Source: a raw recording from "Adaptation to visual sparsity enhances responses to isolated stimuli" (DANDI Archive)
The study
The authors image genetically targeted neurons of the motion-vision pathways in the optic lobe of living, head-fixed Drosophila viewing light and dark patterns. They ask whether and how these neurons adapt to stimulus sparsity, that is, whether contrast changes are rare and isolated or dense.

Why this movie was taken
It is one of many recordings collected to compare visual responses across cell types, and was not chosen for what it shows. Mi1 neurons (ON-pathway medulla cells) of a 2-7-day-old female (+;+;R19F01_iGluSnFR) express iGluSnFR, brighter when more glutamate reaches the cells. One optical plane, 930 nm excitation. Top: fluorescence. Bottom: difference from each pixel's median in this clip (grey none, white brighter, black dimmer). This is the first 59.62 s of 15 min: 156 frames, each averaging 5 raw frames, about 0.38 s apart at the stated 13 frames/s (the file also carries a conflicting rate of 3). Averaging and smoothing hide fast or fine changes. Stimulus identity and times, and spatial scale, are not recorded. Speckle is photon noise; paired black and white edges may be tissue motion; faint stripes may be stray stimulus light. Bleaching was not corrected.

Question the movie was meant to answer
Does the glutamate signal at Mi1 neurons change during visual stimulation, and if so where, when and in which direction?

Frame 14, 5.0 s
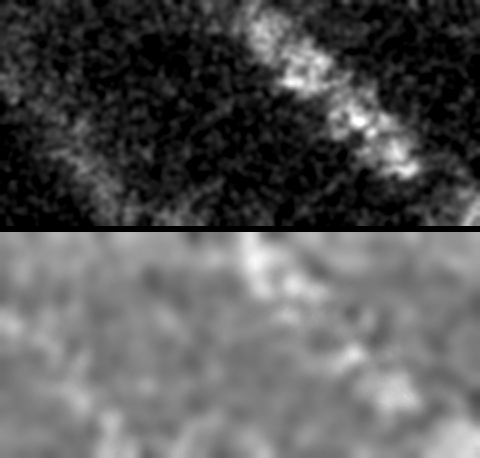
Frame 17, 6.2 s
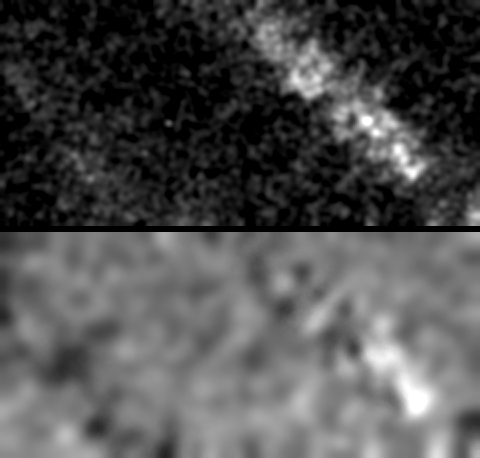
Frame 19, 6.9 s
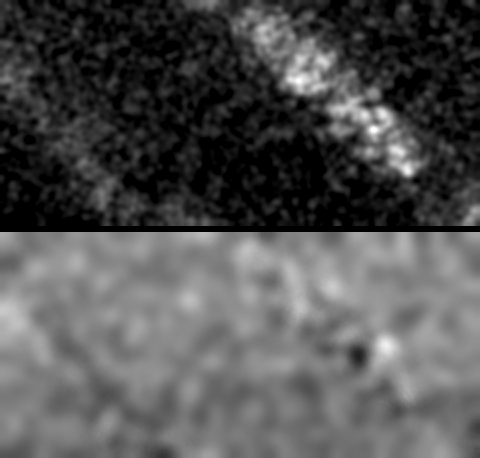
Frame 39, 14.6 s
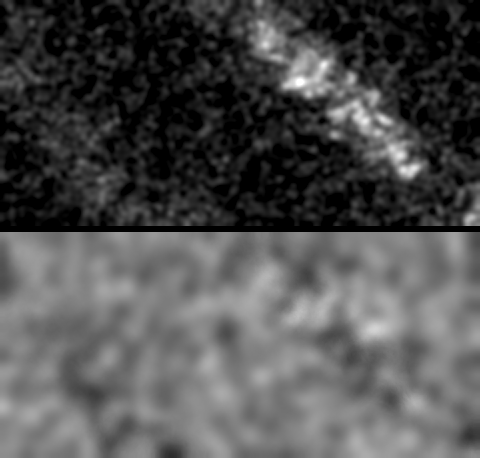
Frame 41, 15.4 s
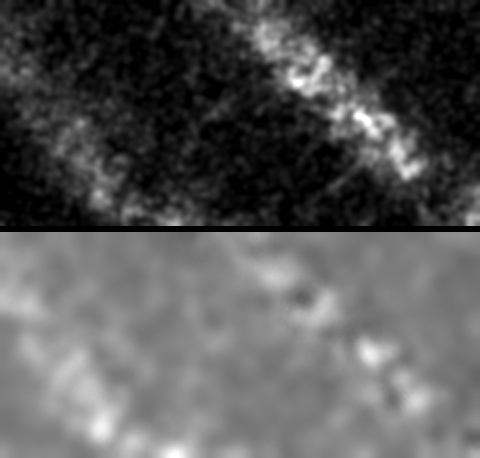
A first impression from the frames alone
Horizontal level steps inside transition frames support the grain being stimulus light and contaminate some apparent glutamate gains. Seen: at 10.0 s, just before a grainy spell, the upper half of the difference image is darker and the lower half brighter. At 5.0, 6.9 and 17.3 s, as grain subsides, the upper part is brighter and a lower part darker. Inference: if lines are scanned from the top, light came on partway through a scan in the first case and went off partway in the others, so grainy would mean lit, independently of the Mi1 signal. The mean background then changes little in fully lit frames perhaps because an offset is removed per frame, which would also explain extra noise without extra level. Part of the upper-field gains at 5.0 and 17.3 s, including the strong layer's upper columns, may therefore be additive light. The notes' statement that the background hardly changes is too simple for these frames. The 15.4 s rise shows no obvious step and is safer.

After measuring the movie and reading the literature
Stimulus light probably leaks into the glutamate movie
Horizontal brightness steps in this fly-brain movie mark moments when a flashing light, most likely the visual stimulus, switched on or off midway through a scan, so the grain is leaked light and distorts a few apparent glutamate changes.

The reader saw horizontal steps in the background and proposed that grainy spells are stimulus light switched partway down a scan. Row profiles of unaveraged raw frames, the best test, were not available, and stimulus times are unrecorded. What follows rests on 5-frame averages.

Seen: the tissue between the layers has little label, yet its row averages step sharply in 9 of the first 46 frames and in none of the 110 later ones. The reader's four frames are all confirmed. Upper rows are dark where grain begins and bright where it ends, in 33 of 33 detected steps over five recordings. In 25 of 31 steps the brighter half is also noisier in the same frame; six went the other way.

Because each frame averages five raw frames, a mid-scan switch should step by a fifth of the light level. That gives about 44; excess shot noise gives 50-53 and a wave fit 38, agreement only in rough size. The wave, seven pulses of about 1 s every 2 s scanned from the top, fits the main movie with r2 0.42, against 0.00 for reversed scanning and at most 0.04 in later, unlit windows. Five expected edges not seen fall at the field's border. But two of nine seen edges lie far from the predicted row, and over five movies 37 of 70 predicted edges were not detected, so the pulses are not perfectly regular or the detector misses many.

Averaging, smoothing and per-frame background subtraction cannot make a within-frame step, although the subtraction explains why fully lit frames show no raised mean; it is documented. Additive leaked light is the best account (about 96%). That it is the visual stimulus is inferred.

The warning about false gains is right in part. Correction cuts the strong layer's upper part from 13.6 to 8.5 at 17.3 s but only from 15.4 to 13.9 at 5.0 s; it matters more at 9.2 s (9.3 to 2.6) and 13.1 s (12.6 to 6.9). The 15.4 s rise is unchanged.

The faint layer's dimming in light survives correction (-13.8). Its size varies across flies, nearly vanishing in one whose other layer rises. Reduced L1 glutamate release in light is a likely, untested cause.

Leaked stimulus light is a known problem: PMC9041195, the nearest paper opened, describes it, as does PMC7515906. The source paper was not found. This is a well-supported artefact, useful for timing and cleaning these files.

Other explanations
1) Detector gain or laser power change: predicts scaling with fluorescence; the dim background steps instead, and the strong layer does not follow in proportion. About 2%. 2) Tissue motion: cannot readily give horizontal edges in cell-free background tied to noise; below 1%. 3) Glutamate itself: does not explain background steps; below 1%. 4) Movie processing: per-frame subtraction adds one constant per frame and cannot make a within-frame step, but sets which half looks above or below zero. Five-frame averaging cannot create the edge either; it shrinks it to about a fifth. Splices or border fills would not predict noise; about 1%. 5) Another light on the same program: not distinguishable here, about 3%.

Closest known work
Nearest, opened: PMC9041195, which says stimulation light can interfere with two-photon detection and leave light artefacts in the image, and gates LEDs to the scan retrace. Same phenomenon; it does not treat fly Mi1 recordings or read stimulus times from the leak in the passages seen. PMC7515906 (opened): Drosophila medulla set-up stating that light in the detection range gives an image artefact; same cause, solved by filters. PMC11025907 (opened): insect projector device; the passage found concerns screen light bleeding only. PMC6079023 (not opened, abstract): activating L1 lowers Mi1 calcium; bears on the leftover layer signal only. Left as new: only the pulse timing in these particular files.

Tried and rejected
Lit fractions per half scattered from -0.22 to 1.77, so they are used for direction only. Reversed scan and later-window fits rejected in the main movie. Faint-layer dimming as a subtraction artefact rejected in the main movie: lit minus dark -13.8 after correction, 0 of 71 shifted schedules as large (shifts overlap and all lie in the unlit part, so not an exact p-value). It is not uniform: left layer -25.8, -22.5, -6.3 and -1.9 in the other four, while the right layer rose +5.7 in rec_16123918. No claim about all Mi1 recordings is made. 'Accurate to a fraction of a raw frame', in my first draft, is withdrawn.

